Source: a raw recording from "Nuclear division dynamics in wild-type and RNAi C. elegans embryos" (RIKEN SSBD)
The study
A collection of 3D time-lapse DIC recordings of early C. elegans embryos, either wild type (N2) or with one gene silenced by RNAi, made to measure nuclear division dynamics.

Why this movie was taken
It is one of the RNAi recordings, of a single embryo after silencing of him-10 (R12B2.4). Nobody chose it for what it shows, so it may be uneventful. Imaging is label-free DIC, so there is no fluorescent marker and grey levels do not report any molecule. The six panels are six focal planes of the same embryo, 3.5 µm apart, in reading order; a nucleus can pass from one panel to the next, and one nucleus may appear in more than one panel. Scale is 0.158 µm per pixel. There are 180 frames, 40 s apart, from 0 to 119.3 min; time since fertilisation is not recorded, and anterior is not marked. Each frame was shrunk and divided by its median brightness, so overall brightness cannot be compared over time. 26 frames are missing from this copy and are black. No untreated embryo is shown alongside.

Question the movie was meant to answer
When, where and in what manner do nuclei divide in an early embryo after him-10 RNAi?

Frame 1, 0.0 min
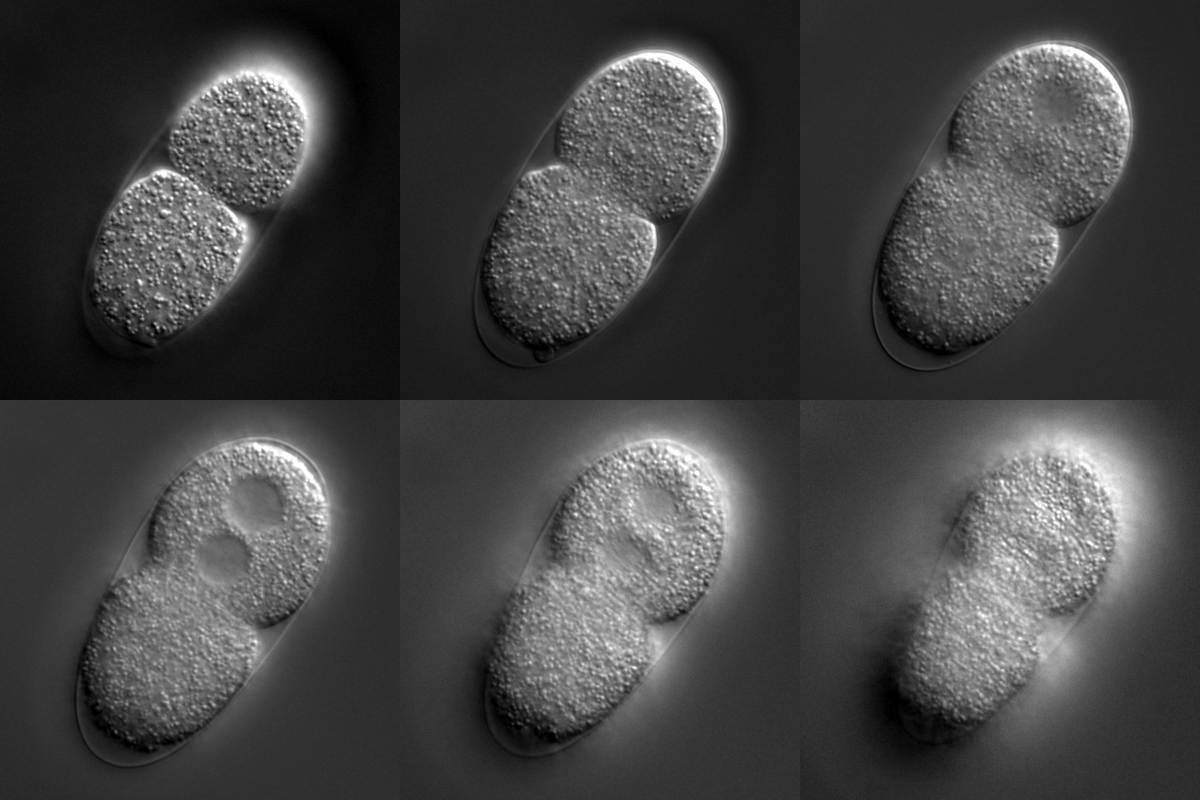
This is a one-cell *C. elegans* embryo, still preparing for its first mitosis. After fertilisation, the sperm-derived centrosomes normally polarise the actomyosin cortex. Microtubules then bring the oocyte pronucleus to the sperm pronucleus, and the joined pair centres and rotates before a spindle forms and divides the zygote unequally into AB and P1. HIM-10 is the worm Nuf2, a subunit of the NDC80 complex that couples kinetochores to spindle microtubules. In other work its loss impairs chromosome alignment and segregation, and with weak kinetochore attachment the poles separate too early. The recording therefore probes mitosis and the nuclei it produces, while pronuclear migration should need little kinetochore function.

Both pronuclei are intact, smooth discs that exclude yolk granules, and they lie in the same half of the embryo, separated by only a narrow strip of cytoplasm. The deep waist is most likely the pseudocleavage furrow, a transient cortical contraction: it looks almost complete near the surface, but granular cytoplasm runs through it in the middle planes, and the other half has no nucleus. A small body at the far end is probably a polar body, which would make that end anterior and the pronuclear half posterior. The pronuclei would then be close to meeting, with the one nearer the waist being maternal. No kinetochore defect can be judged yet.

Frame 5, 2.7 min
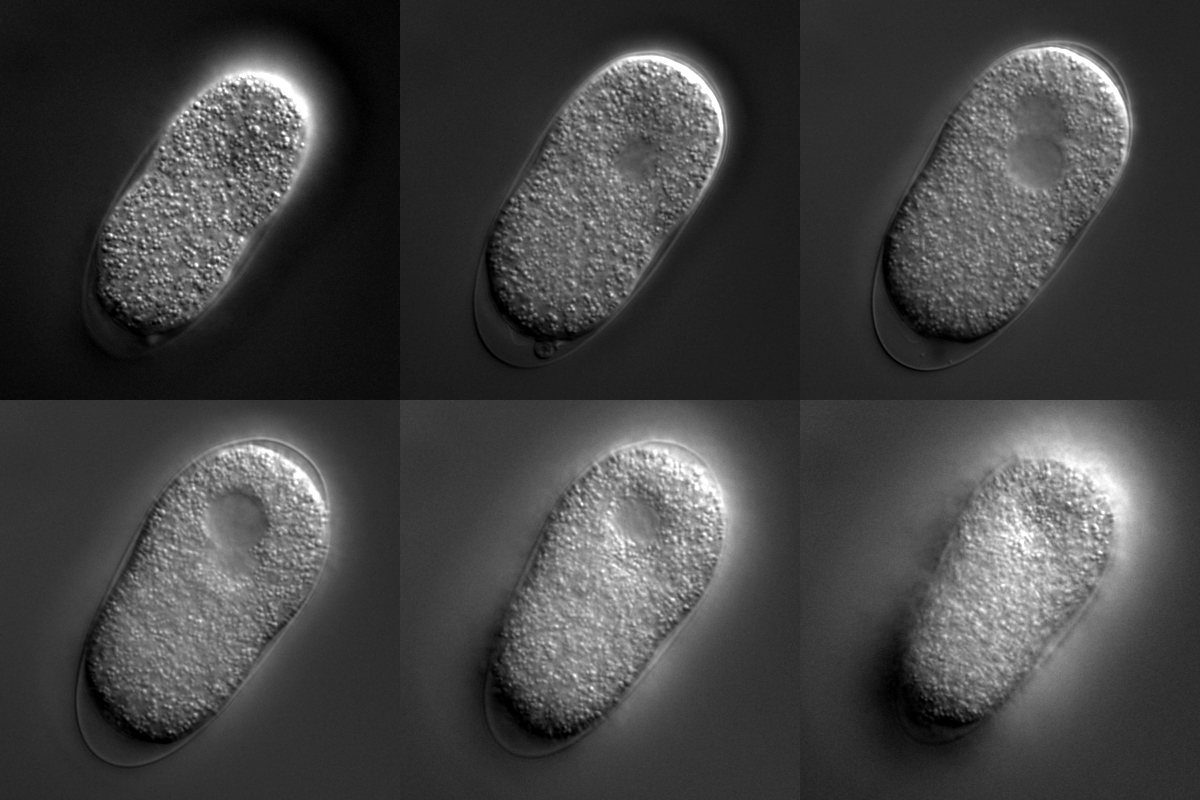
The zygote has relaxed its pseudocleavage furrow and brought its pronuclei together. The waist opens without leaving a membrane between the halves, confirming that it was not a division. One flank smooths out by about 1.3 min while the other stays notched a little longer, and only slight indentations remain at 2.7 min. Loss of cortical actomyosin tension is the likely cause.

The pronuclei already touch at 0.7 min. The presumed maternal one closes the gap, as expected if dynein draws it along microtubules from the sperm centrosomes. It also shifts into shallower planes than its partner, so the pair now lies tilted through the focal stack. The presumed paternal pronucleus has moved slightly away from the posterior end, possibly the start of centration, but the pair is still clearly posterior. Both remain intact, so the chromosomes have not yet met spindle microtubules. Normal-looking meeting fits HIM-10 being dispensable here, although knockdown strength is unknown.

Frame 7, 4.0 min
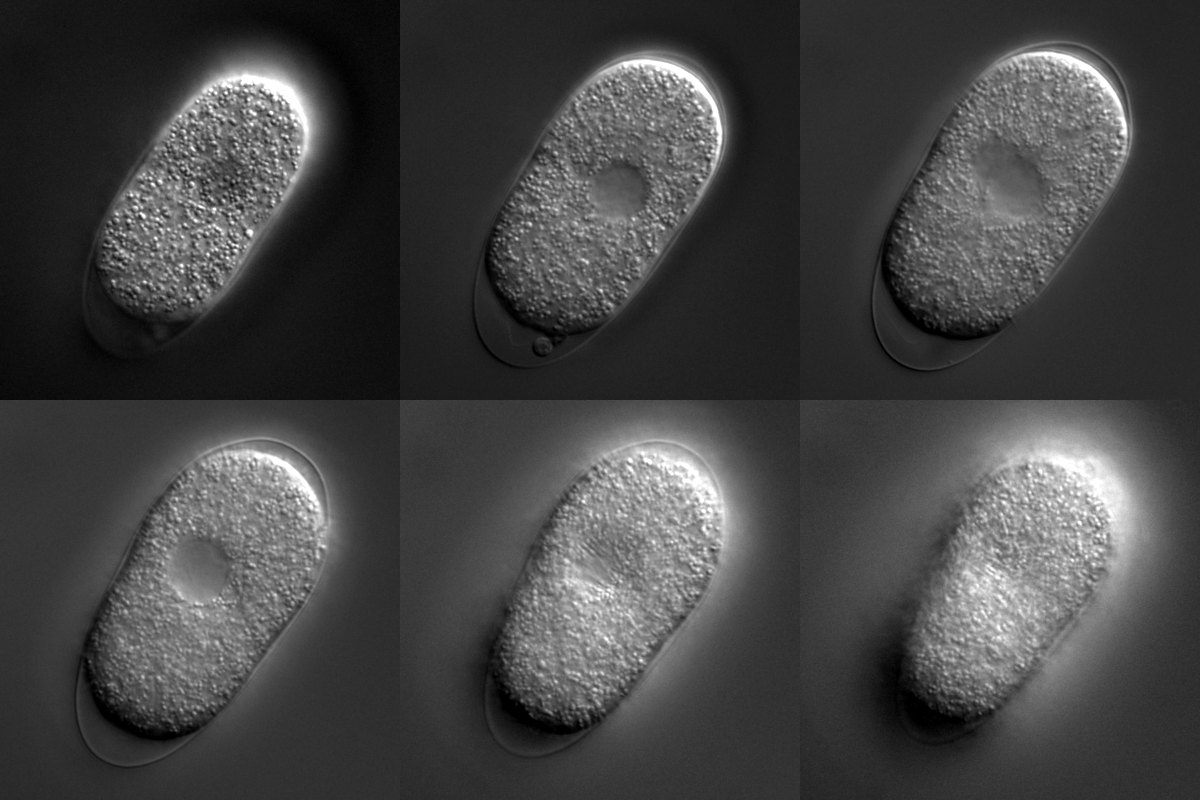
The zygote carries its joined pronuclei to its centre and turns them. By 3.3 min both have moved anteriorly, and by 4.0 min they lie near mid-length. The deeper, presumed paternal pronucleus covers roughly 8 µm in 1.3 min, supporting the earlier suspicion that centration had begun. In other work, dynein pulling along the astral microtubules of the sperm centrosomes drives this movement.

The line joining the pronuclei, previously with a clear lengthwise component, now runs mainly across the embryo and through its depth. Since the centrosomes normally flank the junction between pronuclei, this turn probably brings them toward the anterior-posterior axis, where the spindle should form. Streaked yolk beside the pair may mark an aster, but no centrosome is resolved.

Both pronuclei keep distinct, smooth outlines, so nothing shows envelope breakdown or spindle assembly. Centration and turning proceed despite him-10 RNAi, as expected for steps that need no kinetochores. The last flank indentations have nearly gone.

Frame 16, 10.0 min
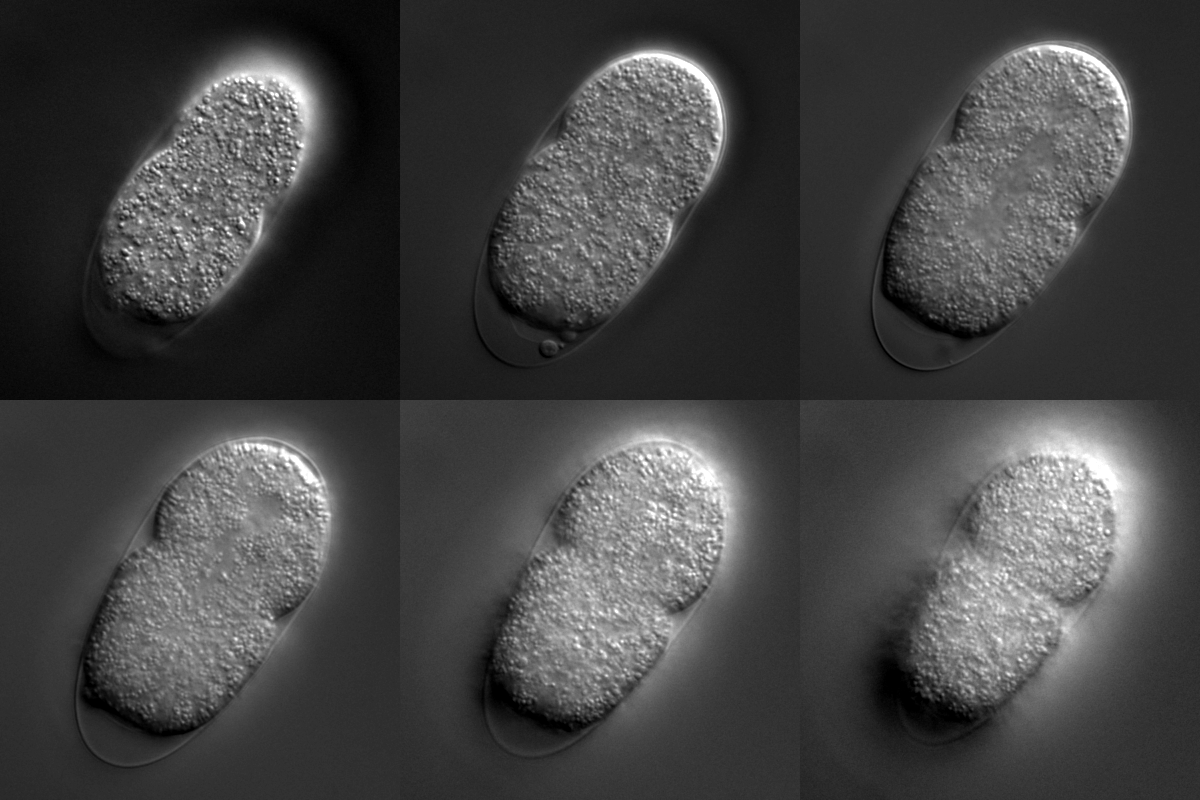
The zygote has entered mitosis, built its spindle on the long axis and begun cytokinesis. The pronuclei shrink and blur by 6.0 min and are largely lost by 6.7 min, so envelope breakdown has probably opened the chromosomes to microtubules. A yolk-poor spindle region then forms near the centre and lengthens, supporting the earlier inference that the centrosomes were turning onto this axis. By 10.0 min, yolk-free patches that probably mark the asters lie in opposite halves, the posterior one somewhat deeper.

The furrow cuts in from both flanks between 9.3 and 10.0 min, probably through RhoA-driven actomyosin contraction positioned by spindle and asters. It leaves a larger presumed AB and smaller P1, and is not yet complete in the middle planes.

Cleavage starts about 3.5 min after breakdown, so nothing suggests a long mitotic arrest. Chromosomes are unresolved and sampling is coarse, so neither missegregation nor premature pole separation can be judged; the re-forming nuclei will be more telling.

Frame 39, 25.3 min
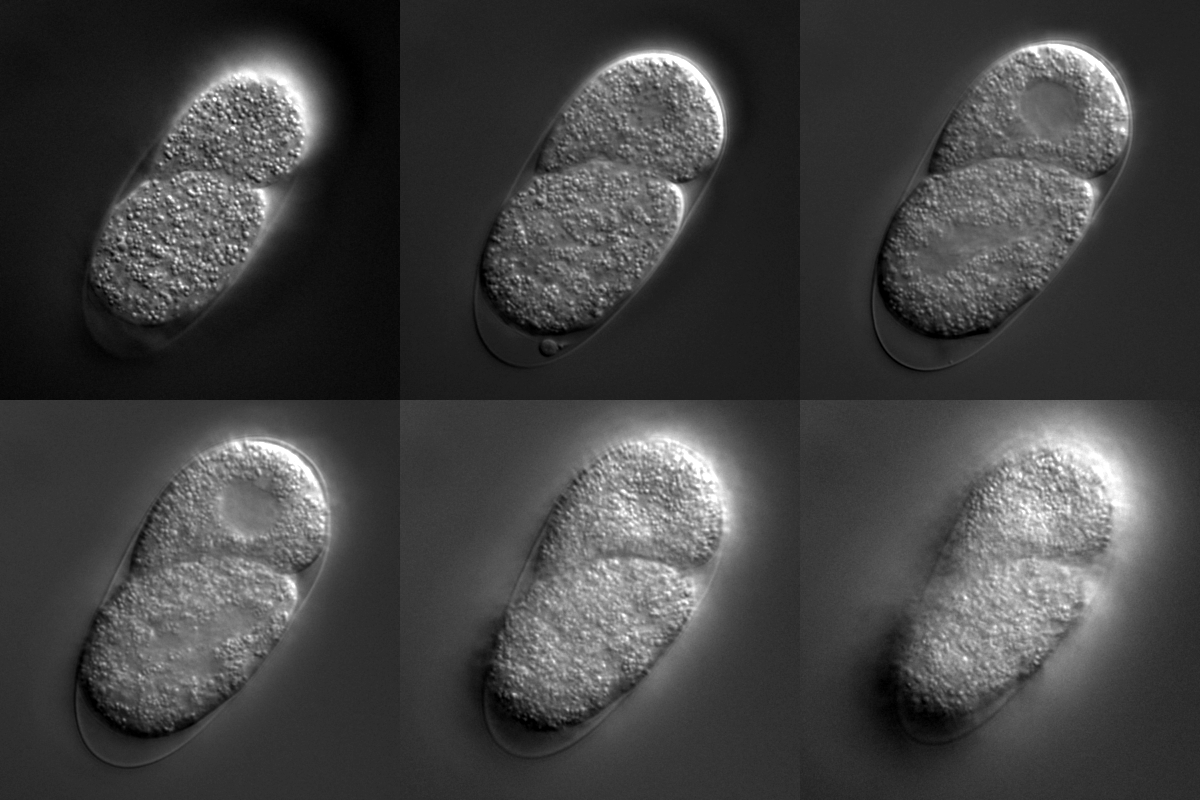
The embryo has completed its first division, passed through interphase, and sent AB into mitosis ahead of P1. The membrane fully separates the cells by 12.7 min. By 15.3 min each has one obvious round nucleus, AB's still near the new boundary; AB's is larger and central by 20.0 min, consistent with nuclear import and microtubule-based centring.

AB's nuclear outline softens by 22.7 min, probably marking envelope breakdown. By 25.3 min a long yolk-poor spindle region lies oblique to the embryo's long axis and AB has stretched the same way, suggesting anaphase elongation against the eggshell. P1's nucleus remains intact. The larger cell dividing first supports the AB/P1 assignment; in wild type, PAR-dependent cell-cycle regulators and checkpoint activity delay P1.

No extra nuclei or split nucleus are visible after the first division, so gross missegregation is not evident. Micronuclei, lost chromosomes or weak knockdown could still escape detection.

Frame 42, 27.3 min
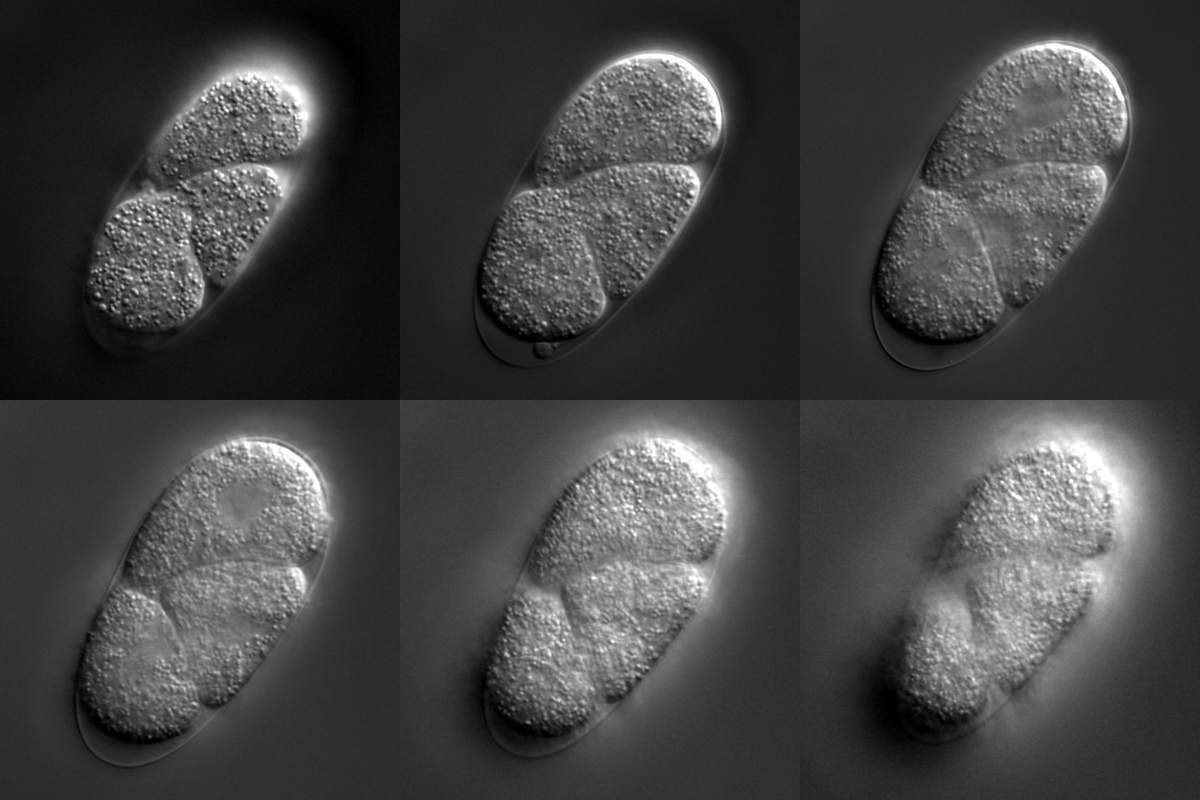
AB completes its furrow while P1 enters mitosis behind it. At 26.0 min the cleavage furrow cuts in mainly from the flank opposite the AB-P1 contact corner. It deepens fastest near the embryo's surfaces by 26.7 min, while cytoplasm still bridges the middle planes, and by 27.3 min a boundary separates the daughters in nearly every plane. One-sided ingression is common in early *C. elegans* blastomeres, where a contractile actomyosin ring need not close evenly.

Because the spindle was oblique, one daughter now occupies the anterior end (presumed ABa) and the other is wedged alongside P1 (presumed ABp).

P1's nucleus loses its crisp outline from 26.0 min and becomes a smaller, irregular yolk-poor area by 27.3 min, probably marking envelope breakdown. It follows AB's by about 4 min, preserving the expected AB-first order.

Both AB daughters hold diffuse yolk-poor patches but no clear nuclei yet. The furrow was not visibly blocked, although a thin chromatin bridge could go undetected.

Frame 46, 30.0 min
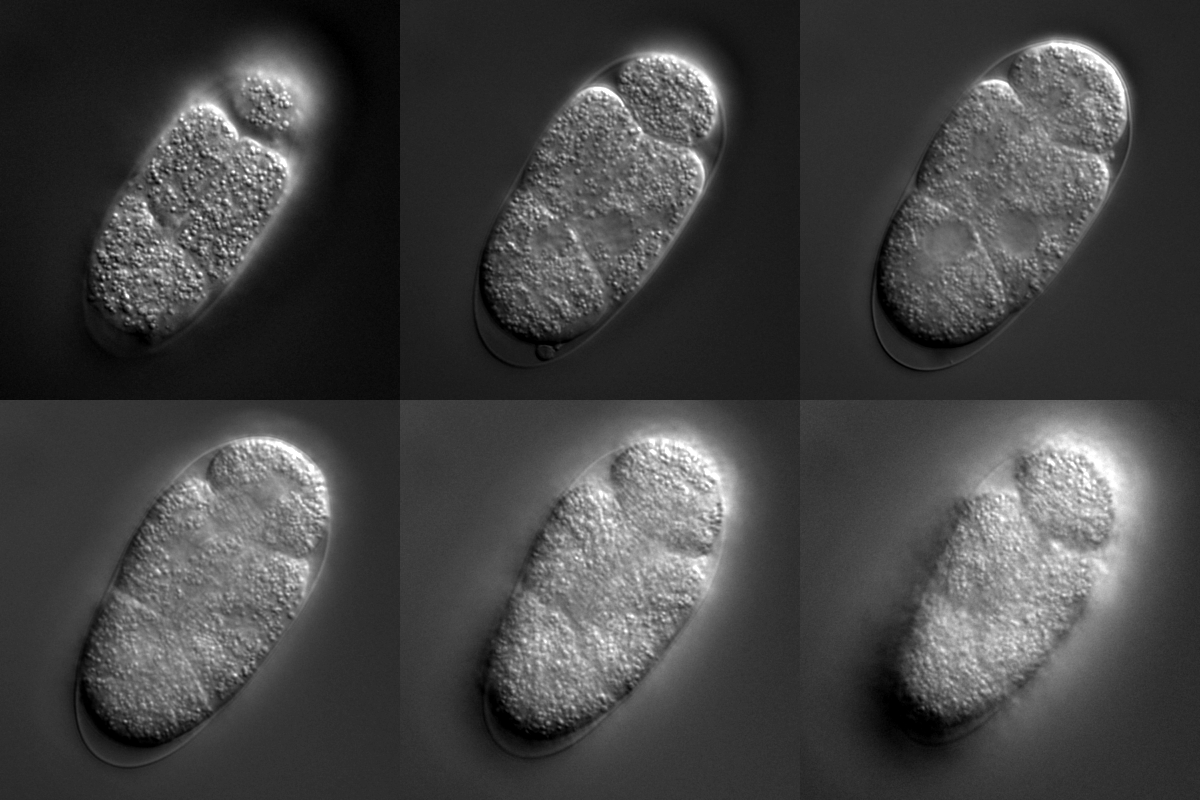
P1 divides, giving the embryo its four-cell arrangement, while the AB daughters rebuild their nuclei. A yolk-poor spindle region lies obliquely across P1 at 28.0 to 28.7 min. By 30.0 min a deep furrow separates a smaller posterior cell (presumed P2) from a larger one beside ABa and ABp (presumed EMS). The unequal split fits a spindle displaced toward the posterior, which in other work depends on PAR-controlled cortical pulling. Cleavage looks complete near the surface, but yolk-poor cytoplasm still blurs the P2-EMS border in the middle planes.

P1 cleaves about 3 min after its nuclear outline faded, so it too shows no long mitotic arrest. The border between ABp and P1, now EMS, becomes faint, more likely because the membranes tilt or press flat than because the cells fuse.

ABa and ABp each show one round nucleus from 28.7 min, sharper by 30.0 min, with both close to their shared boundary. No extra nuclei are evident, although small chromosome losses could remain hidden.

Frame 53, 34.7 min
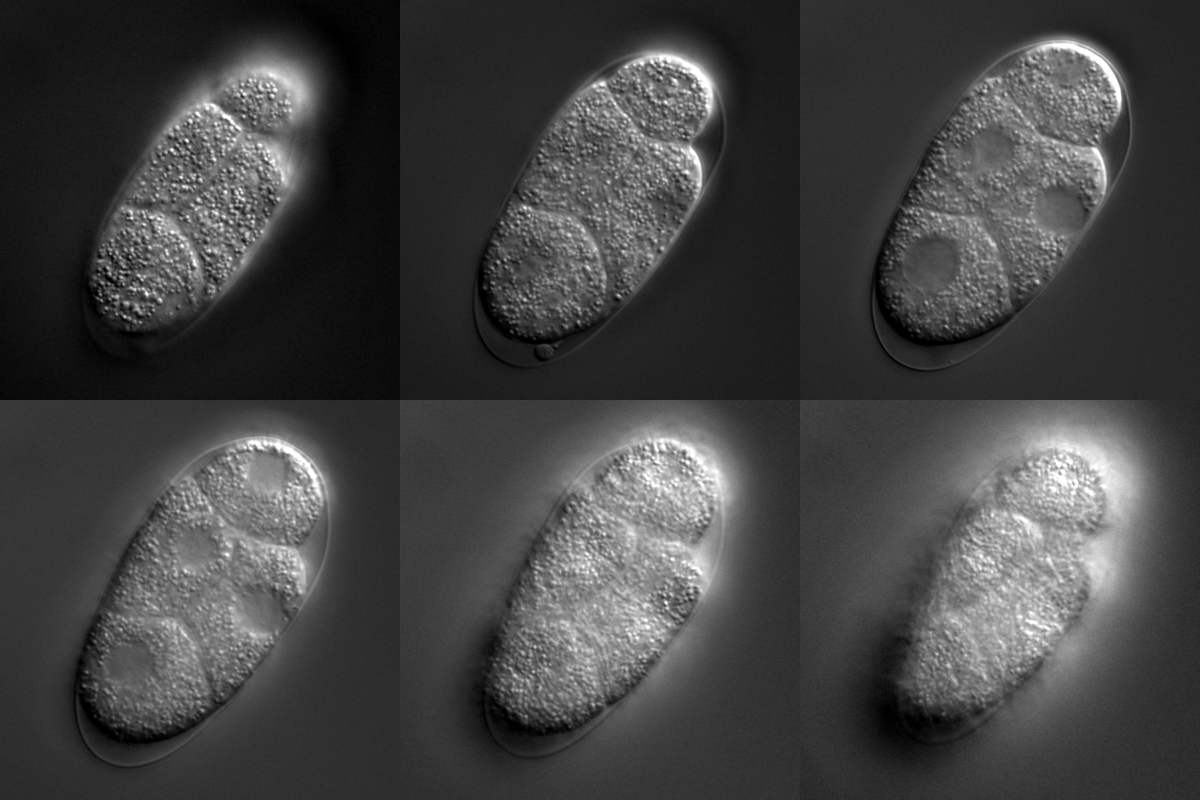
All four cells are in interphase, rebuilding nuclei and settling against one another before the next divisions. P1's daughters re-form theirs after the AB pair: P2 shows a round nucleus by 31.3 min, while a small clear patch in EMS beside the P2 border becomes a distinct nucleus by 32.0 min and then moves away from that border. ABa's nucleus enlarges, and ABp's shifts from the ABa boundary toward its outer flank, fitting nuclear import and probably microtubule-based positioning.

P2 stays rounded until about 34.0 min, then flattens against EMS and ABp. ABa bulges into its neighbours with a smooth curved border. Relaxing cortical tension plus adhesion probably explains this spreading. A lengthwise EMS-ABp membrane is clear near one surface by 34.7 min, supporting the earlier view that these cells had not fused.

Each cell has one smooth nucleus and no visible micronuclei, so gross missegregation remains unsupported; small chromosome gains or losses would not show.

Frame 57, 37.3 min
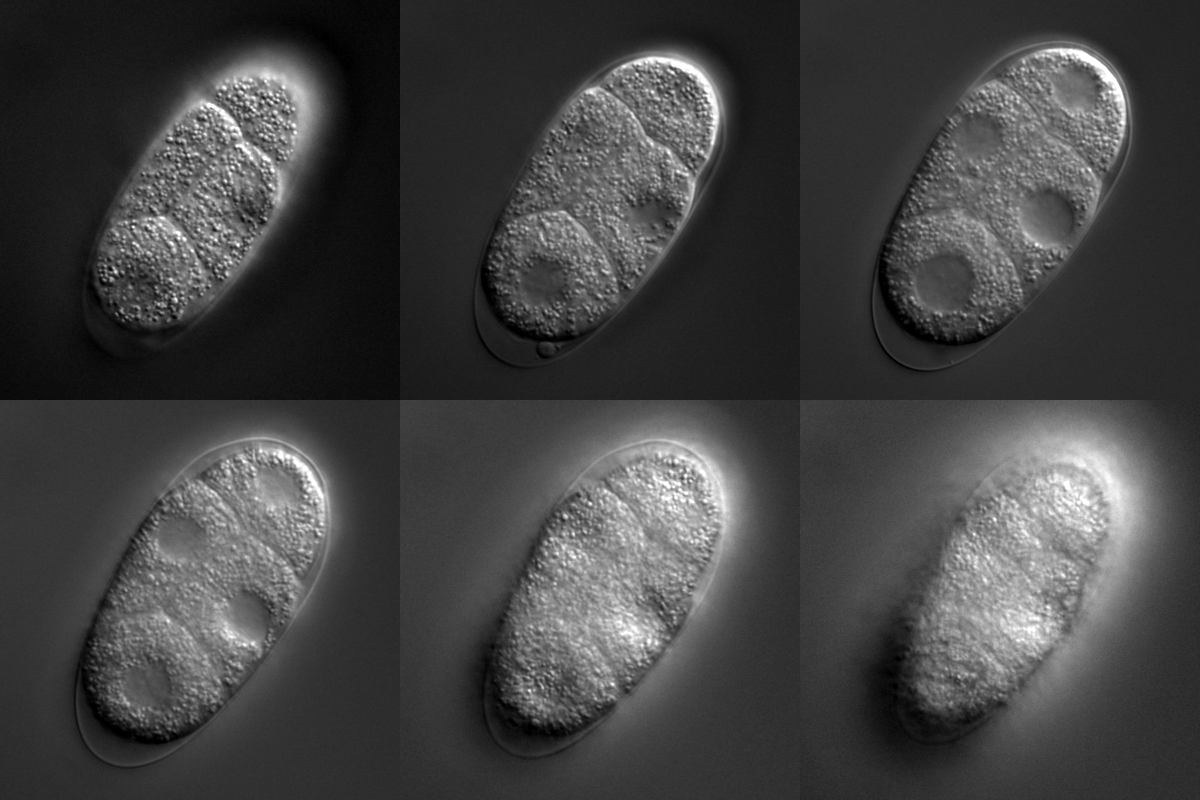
The four-cell embryo is still in interphase, but the AB daughters look closest to their next mitosis. ABa and ABp nuclei swell and clear into large, smooth discs, while EMS and P2 nuclei stay smaller. This fits continued nuclear import and the faster AB cycle known in wild type, though cell size also influences nuclear size. From 36.0 min the ABa nucleus reaches a shallower plane and sits more centrally in its cell. P2's nucleus also shifts shallower. ABp's nucleus becomes clear in shallower planes too, and by 37.3 min yolk streaks radiate beside it, possibly marking growing centrosomal asters.

P2 keeps spreading against ABp and EMS, and the notch between P2 and ABp at the outer flank shrinks markedly by 36.7 min. That contact matters because, in other work, P2 signals to ABp through APX-1 and GLP-1.

No envelope has broken down, and every cell still shows one round nucleus. The coming AB-daughter mitoses will test kinetochore function again.

